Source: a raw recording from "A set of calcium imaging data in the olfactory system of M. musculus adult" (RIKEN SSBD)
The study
In vivo two-photon GCaMP imaging at several levels of the adult mouse olfactory system, comparing activity during nasal airflow (natural breathing, artificial sniffing or continuous flow) and during odors at several dilutions.

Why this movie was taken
It is one trial of many, collected to compare airflow and odor conditions. The odor is octylamine 1:100 with continuous nasal airflow instead of sniff pulses (both inferred from file labels; the odor itself may be pulsed). The target is mitral/tufted cells, inferred to be their dendrites in glomeruli; the GCaMP variant is not recorded. Both panels show the same 509 x 24 µm strip, 0.66 µm per pixel. Top: gray fluorescence, lightly smoothed. Bottom: dF/F against the mean of 47-52 s, 4 µm blur; black no change, red +30%, yellow +80%, white +150% or more, blue -25%, cyan -50%. There are 207 frames, 0.106 s apart, each the mean of 3 scans, covering 47.0-68.8 s of a 76 s recording. No stimulus or breathing trace exists; odor onset at about 54 s is only inferred, from signal timing in sampled trials of the series. No motion or bleaching correction, so shifts or drift may mimic signal.

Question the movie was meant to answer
Does mitral/tufted calcium signal change around odor delivery under continuous airflow, and if so where along the strip, when and with what time course?

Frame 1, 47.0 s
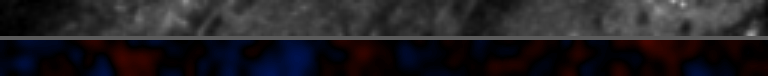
Mitral and tufted cells are the output neurons of the olfactory bulb, and this strip probably crosses several glomeruli where their apical dendrites branch into tufts. In each glomerulus, axons of sensory neurons sharing one odorant receptor release glutamate onto those tufts. Depolarization then lets calcium in through voltage-gated channels and NMDA receptors, and GCaMP brightens, lagging the spikes. Periglomerular and short-axon cells restrain the input, and granule cells inhibit the lateral dendrites, so an odor can excite some glomeruli and suppress others. Many sensory neurons also respond to airflow pressure, so continuous flow may set an adapted, tonic level of drive without the sniff rhythm that normally packages input. The trial asks what octylamine, an amine, adds to that background.

The cells are now at baseline, several seconds before the inferred odor onset. Resting GCaMP fluorescence outlines textured, neuropil-like regions separated by dimmer gaps, with a few bright points and dark, rounded holes near one end that may be unlabelled cell bodies or vessels. Weak rises and falls are intermingled along the strip and no region stands out as strongly active. They could be spontaneous activity, but photon noise or slight tissue movement would look the same in one frame.

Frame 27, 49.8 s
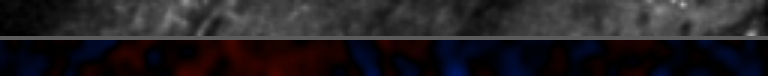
The mitral and tufted dendrites stay at baseline under continuous airflow, with no region building a sustained calcium rise or fall. Weak changes, mostly well under 30%, switch sign within about half a second. The broad slight rise now near the thin oblique process, possibly a dendrite or vessel edge, is no larger than these swings.

The neuropil beside that process dims gradually from about 48.4 to 49.3 s and recovers by 49.8 s. A brief drop in tonic firing is possible, but the process itself brightens during part of the dip, and opposite changes on either side of a sharp edge are what a small tissue shift would give.

No rhythm shared along the strip is evident, which would fit airflow without sniff pulses, though noise could hide a weak one. Because these seconds also help define the reference, they show the size of the flicker an odor response must exceed, not the absolute level of tonic activity.

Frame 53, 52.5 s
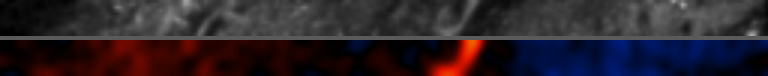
A single thin process near the middle of the strip, separate from the oblique one noted earlier, becomes active before the inferred odor onset. It is barely distinguishable until about 51.1 s, then reaches roughly +30% by 51.6 s, fades to about +10% by 52.0 s and climbs higher, to about +45-50%, at 52.5 s. The rise follows its curved course and includes what looks like a branch or bend, while the adjoining neuropil stays near baseline. This suggests repeated spike bursts in one cell, probably a mitral or tufted dendrite. In slices, external tufted cells burst intrinsically, but this cell's type is unknown, and airflow-driven input is also possible.

A focus shift could also bring the process into view. At 52.5 s, neuropil toward one end rises weakly while neuropil toward the other dims, perhaps from movement, but the 51.6 s rise has no such clear opposite pattern. Those broad changes are too brief to call a response.

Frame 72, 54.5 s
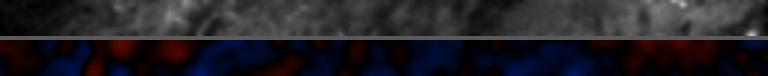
The burst in the mid-strip process ends: it drops from about +45-50% to roughly +20% by 52.8 s and is near baseline by 53.1 s. Calcium pumps and exchangers clear thin dendrites quickly, so this decline would fit spiking stopping and GCaMP unbinding calcium, although tissue returning to its earlier focus could look the same. A faint rise along the same course at 54.2 s is only about 5%, with slight dimming of the neuropil beside it, too little to count as a new burst.

Neuropil toward the end that had weakly brightened at 52.5 s now dims broadly, deepest at about 53.7 s (about -12%) and still low at 54.2 s, then is back near baseline in patches at 54.5 s. A pause in tonic firing is possible, but the dip starts before the inferred odor onset and resembles the earlier one, so slow tissue movement is at least as likely.

No glomerular region shows a sustained odor response yet; odor travel and sensor lag could still delay one.

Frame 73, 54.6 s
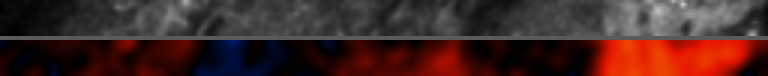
Mitral and tufted dendrites in one compartment, at the end with the bright points and dark rounded holes, now activate together, the first compartment-wide event above the baseline flicker. Within one frame (about 0.1 s), calcium signal rises from near baseline to roughly +30-40% across about 100 µm. That width, with a sharp border against quieter neuropil, suits one glomerulus, a little larger than the mouse median of about 78 µm (PMC12686850). The raw fluorescence brightens too while its dark gaps stay in place, so tissue movement is an unlikely cause.

Probably octylamine has reached sensory neurons whose axons converge here, and their glutamate depolarizes many tufts at once. In slices, gap junctions and glutamate spillover synchronize sister cells, which could help explain the even rise. The timing fits the inferred odor onset, but no stimulus trace confirms it.

Mid-strip neuropil rises by only about 10%, but its baseline is so steady (about 1.5%) that it is probably joining already. The dimmed patch nearer the other end was already low at 54.5 s, so it does not show odor-driven inhibition.

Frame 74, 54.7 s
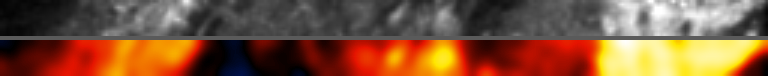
Octylamine, if it is the trigger, is now recruiting mitral and tufted dendrites in several compartments, not just one. The first compartment climbs from roughly +35% to about +115% in one frame, so calcium is still entering faster than it is cleared. Neuropil near the opposite end, about 90 µm wide, jumps from near baseline to about +50%. Mid-strip neuropil averages +40% and reaches +60-80% in patches, perhaps tufts or single dendrites driven harder than their neighbours. Raw fluorescence brightens in all three while its texture holds, so activity fits better than movement.

These compartments are probably different glomeruli. Receptors with higher affinity for the odor would drive theirs sooner and harder, although a weaker response also takes longer to emerge from noise.

The patch beside the far-end compartment, across the oblique process, stays near baseline. It is not being recruited yet, but it is not dimming further, so inhibition remains unproven.

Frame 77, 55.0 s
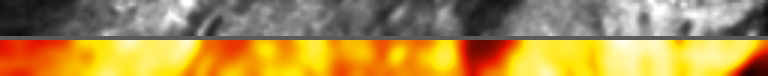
Octylamine, if it is the trigger, has now recruited mitral and tufted dendrites along nearly the whole strip, but in sequence. The first compartment reaches about +140-150% at 54.8-54.9 s, then falls to roughly +115% by 55.0 s. The far-end compartment peaks near +110% at 54.9 s and is just starting to ease. Neuropil beside the first compartment climbs later, from about +20% to +95%. The patch beside the oblique process stays near baseline through 54.8 s, then jumps to +50-80%, and the process itself brightens with it, so this territory is recruited about 0.2 s after the others.

Staggered starts probably reflect glomeruli with different receptors, though early local inhibition could also delay some. In juxtaglomerular cells too, odor-onset latency spreads over about 150 ms and depends mainly on the glomerulus (PMC6397951). The dark gap rises less than the neuropil on either side, so scattered light does not explain the spread.

The early decline in the strongest compartment means its input is already weakening. If the odor comes in brief pulses, this may simply be the end of one; receptor adaptation or periglomerular feedback could do the same.

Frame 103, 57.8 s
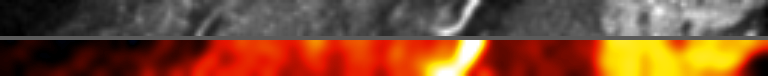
Mitral and tufted dendrites now pulse together: the response comes in waves about 0.61 s apart, five so far, although the airflow is continuous. The first compartment peaks near +125-140% at 54.8, 55.6, 56.1, 56.7 and 57.4 s and falls to about +45-50% between. No such rhythm preceded onset, so steady airflow or breathing alone is unlikely. Octylamine probably arrives in separate pulses, each bringing a fresh volley of sensory input; the waves are far larger than the slight tissue shift could produce.

Each compartment transforms that train differently. Far-end peaks shrink from about +110% to +40%, with troughs near baseline, as adaptation or growing inhibition would do. Mid-strip peaks stay near +60%. Neuropil across the oblique process, and the process itself, peak about 0.2 s later, suggesting slower drive or early inhibition. Neuropil beside the first compartment answers strongly only once, then stays near +20% with little rhythm.

A curved process along the dark gap, probably the one that burst before onset, emerges at 55.4 s and exceeds +150%, the display ceiling, from 55.9 s. It scarcely pulses, suggesting one cell that turns successive volleys into sustained firing.

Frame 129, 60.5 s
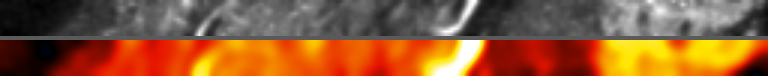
Mitral and tufted dendrites keep following the 0.61 s rhythm through five more waves, ten in all since onset. The first compartment still peaks at about +110-120% (58.0, 58.5, 59.2, 59.8 and 60.3 s) and falls to about +40-45% between, so its drive has weakened little. The far-end compartment peaks within about 0.05 s of it but is weakest near 58 s, at about +25% with a trough at baseline, then regains about +45% by 60.4 s. That partial recovery during continued input argues against steadily deepening receptor adaptation; inhibition that builds and then relaxes is one possibility. The close timing of compartments so far apart fits shared input, most likely odor pulses.

Neuropil across the oblique process keeps its delay of about 0.2 s, so it is often high when the end compartments are low. This lag, rather than mutual inhibition, explains the opposite look, and the process brightens with the same delay, as an active dendrite would.

The curved process stays above +150% throughout, consistent with sustained firing in one cell, although the display ceiling and sensor saturation could hide modulation. The neuropil between it and the first compartment stays near +15-25%.

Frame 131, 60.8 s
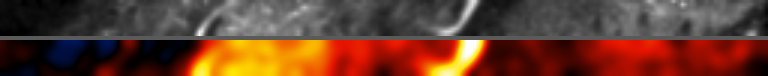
Mitral and tufted dendrites in the two end compartments come down from the tenth wave and fall past their usual troughs. The first compartment drops from roughly +70% to +20% in about 0.2 s, below every earlier trough (about +40-50%), and the far-end compartment from about +35% to near baseline. The fall is no faster than after earlier waves, so it needs no special shutdown: calcium clears as it did between volleys, but spiking has not restarted. The next odor pulse may be late or absent. The first compartment dims with its dark gaps in place, which argues against movement there.

Neuropil beside the oblique process instead reaches about +60-65%, higher and slightly later than its recent peaks, while mid-strip neuropil beyond it falls to roughly +25%. This sharp border, about 85 µm from the process, coincides with the change in response delay and suggests a separate glomerulus with its own drive. Release from inhibition as the other glomeruli quieten might help sustain it, but that is a guess.

The curved process remains near or above +150% along its core, though its strongest signal narrows, so its firing may be easing.

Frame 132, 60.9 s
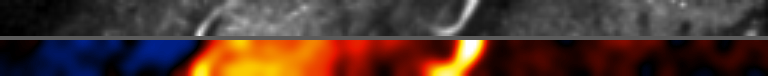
Mitral and tufted dendrites in both end compartments miss a beat: an eleventh wave is due by now, but none comes, so the odor train, if there is one, has probably ended. On the earlier schedule the first compartment should be climbing again; it drops instead from roughly +20% to about +4%, with its dark gaps in place. That drop is slower than the falling side of earlier waves, so ordinary calcium clearance after spiking stops is enough.

Far-end neuropil slips just below its pre-odor level, averaging about -6% and reaching -12% in places. If airflow maintains tonic firing there, an undershoot would mean that firing is reduced, but dips before the odor were as large, so this frame does not show inhibition.

Neuropil across the oblique process stays near +55%, losing its own rhythm but not its calcium, which suggests that something other than the odor pulses now sustains it. Mid-strip neuropil falls to about +15%. The core of the curved process remains near or above +150%, so its cell has not joined the pause.

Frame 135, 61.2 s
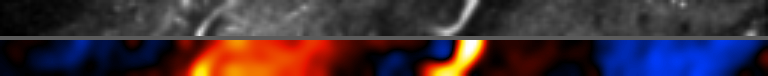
Mitral and tufted dendrites in the first compartment fall below their pre-odor level, the clearest sign of suppression so far. Their signal goes from about -7% at 61.0 s to roughly -15 to -22% by 61.2 s, well outside the compartment's earlier flicker. The dimming fills about 95 µm with a sharp border, close to that of the first activation, while the adjoining neuropil stays slightly positive and the dark gaps hold their place. Such confinement suits one glomerulus better than tissue movement, though a small focus change could contribute. It comes as the waves stop, so it looks like an after-effect of strong drive. Calcium below baseline implies that tonic firing, perhaps driven by airflow, has been cut. Local inhibition or reduced sensory release could do this; in another study, suppressed mitral/tufted calcium nearly always came with reduced glutamate, which favors release (PMC8059884).

The far-end compartment is already back near baseline by 61.2 s. Mid-strip neuropil is near baseline too, dipping below it in a pocket inside the curved process's bend. Neuropil beside the oblique process eases to about +40%. The core of the curved process remains near +150%, consistent with its cell still firing.

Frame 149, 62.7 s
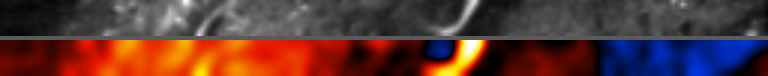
Mitral and tufted dendrites at the two ends now behave oppositely: the far-end compartment reactivates while the first stays suppressed. Far-end neuropil climbs from near baseline to about +45% by 62.7 s, starting in separate patches near 61.4-61.7 s and then filling in. This takes over a second, against about 0.3 s for its first activation, and carries no 0.6 s rhythm. It is therefore probably not driven by further odor pulses; returning tonic input or lifting inhibition could re-recruit the tufts unevenly.

The first compartment deepens to about -25%, reaching -30% in places, at 61.6-61.8 s and recovers to roughly -10 to -15% by 62.7 s, with its border and dark gaps fixed. Lasting over 1.5 s, the drop is no brief fluctuation, which strengthens the case for reduced tonic firing, though slow focus drift remains possible. The divergence means that the same pulse train leaves different after-effects in different glomeruli.

Mid-strip neuropil stays near baseline, and the pocket inside the curved process's bend stays below it, as if suppressed too. Neuropil beside the oblique process holds near +40-50%, and the core of the curved process stays near +150%.

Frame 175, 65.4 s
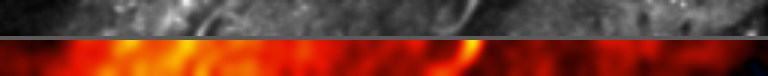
Mitral and tufted dendrites in the first compartment come out of suppression and become mildly active. Their signal climbs from roughly -10 to -15% to near baseline by 63.7 s and about +20% by 65.0 s, with the outer edge recovering last and the dark gaps in place. This two-second climb, unlike the abrupt odor onset, suggests that inhibition is wearing off or sensory release is returning gradually.

The cell behind the curved process is probably slowing its firing: the process thins and dims from near +150% to about +75%, mostly after 63.7 s, and far too slowly for simple calcium clearance after spiking stops. The dim pocket inside its bend rises above baseline over the same period. That neuropil followed the odor waves and then dipped as the first compartment did, so the pairing is better explained by recovery from its own suppression than by a shift, although a focus change is not excluded.

The far-end neuropil and that around the oblique process hold near +35-50%, so the earlier waves have given way to sustained activity there, while mid-strip neuropil rises from about +10% to +20%.

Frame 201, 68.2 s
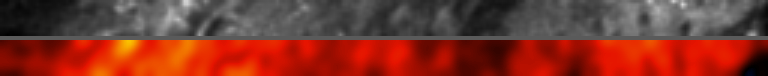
The cell behind the curved process appears to finish its long active period. The process fades unevenly from about +75% to +35% by 66.3 s, regains about +50% at 66.5 s and is down to about +10% by 67.5 s, nearly as hard to distinguish in raw fluorescence as before its first burst. A two-second decline with small rebounds fits firing that tapers off rather than stops at once. The pocket inside its bend changes little meanwhile, so a shift is not needed to explain the fading, though the process leaving focus remains possible.

Mitral and tufted dendrites in the first compartment keep recovering, reaching about +30% with their dark gaps fixed. This is well below their onset peak and may reflect returning sensory drive or a mild rebound from inhibition.

Neuropil between that compartment and the dark gap rises briefly to +25-40% at 66.6 s, then falls to about +10% by 67.2 s. The first compartment and the curved process show smaller bumps at the same time, so brief shared excitation fits better than a purely local burst. Far-end and oblique-process neuropil stays near +30-45%, so activity there outlasts the curved process's signal.

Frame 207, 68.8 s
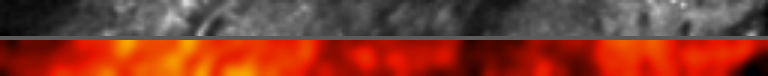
Mitral and tufted dendrites in the outer compartments hold a moderate, sustained calcium rise as the movie ends. The first compartment stays near +30-40% with its border and dark gaps fixed, and far-end neuropil stays near +35-55%. Across the oblique process, neuropil firms from roughly +20-35% to +30-45%, and its border with mid-strip neuropil sharpens again at about the place seen at 60.8 s. That recurrence supports a separate glomerulus, though the increase is small. The curved process remains near baseline, while neuropil between it and the first compartment only flickers.

About 14 s after the abrupt onset, and 8 s after the last wave, these compartments have not returned to their pre-odor level. The 0.6 s rhythm has not come back, so this is probably an after-response: lingering odor, slow network excitation or a post-inhibitory rebound could maintain it. Bleaching would lower the signal, but slow focus drift could raise it. This trial therefore shows ten rhythmic waves, compartment-specific delays and fading, a suppression once they stop, and prolonged activity. Without an odor trace, the pulse times and octylamine's role remain inferred.

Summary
Mitral and tufted cells receive glutamate from sensory axons on their glomerular tufts, and GCaMP reports the calcium that enters as they depolarize, while local interneurons restrain them. From 47.0 to 54.5 s, under continuous airflow, these dendrites only flickered weakly, apart from a mid-strip process that brightened at 51.6-52.5 s. At 54.6 s one compartment about 100 µm wide activated abruptly; far-end and mid-strip neuropil followed within 0.1 s and the rest by 55.0 s. The response then ran as ten waves about 0.61 s apart, the last peaking near 60.3 s, probably one per odor pulse. Compartments followed the train differently: the first kept large peaks, far-end peaks faded and partly recovered, neuropil across the oblique process lagged about 0.2 s, and neuropil beside the first compartment answered strongly only once. The curved process stayed near or above +150% from 55.9 s until about 63 s and faded by 67.5 s. When the waves stopped, the first compartment fell below baseline from 61.0 to about 63.6 s, while the far end reactivated by 62.7 s. Moderate activity persisted in both at 68.8 s.

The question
The movie answers largely yes. Calcium signal is near baseline and without rhythm before 54.5 s, then nearly the whole strip responds, at up to +140-150% in the first compartment, about +110% at the far end and +60-75% in mid-strip and oblique neuropil. The first compartment swings between about +40% and +120% for 6 s, dips to about -25% (61.7 s) and returns to +30-40%. The rhythm is absent before and after, so steady airflow or breathing alone is unlikely to make it, and the slight in-plane tissue shifts are too small. A repeat trial shows the same ten waves and after-effects. With periodic airflow, a rhythm of the same period is present even before the odor, strongest at +/-20% in the first compartment; here it is at most about 2% in the compartments, so continuous flow removes that pacing and the odor train probably restores it. Without odor or breathing traces, pulse timing and octylamine's role remain inferred.

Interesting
1. One shared train leaves each compartment in a different form: steady, fading, delayed or a single onset burst. Receptor kinetics and local inhibition could both do this. I am confident of the pattern, less of its cause. Glutamate imaging in the same glomeruli, with and without GABA blockers, would separate these.

2. The curved process scarcely follows the waves, builds over about 0.5 s and outlasts the last one by about seven seconds. It could be one cell that integrates repeated volleys. My confidence is moderate: the same course recurs in both other trials, which makes a chance focus change unlikely. A calcium-insensitive red label and volume imaging would test this.

3. After the last wave, the first compartment is suppressed while the far end slowly reactivates and neuropil across the oblique process stays high without rhythm. Reduced sensory release is one explanation for the suppression, since mitral/tufted suppression usually accompanies reduced glutamate (PMC8059884); inhibition is another. I am confident of the divergence, not its mechanism. Varying pulse number and concentration would show whether it grows with the preceding drive.

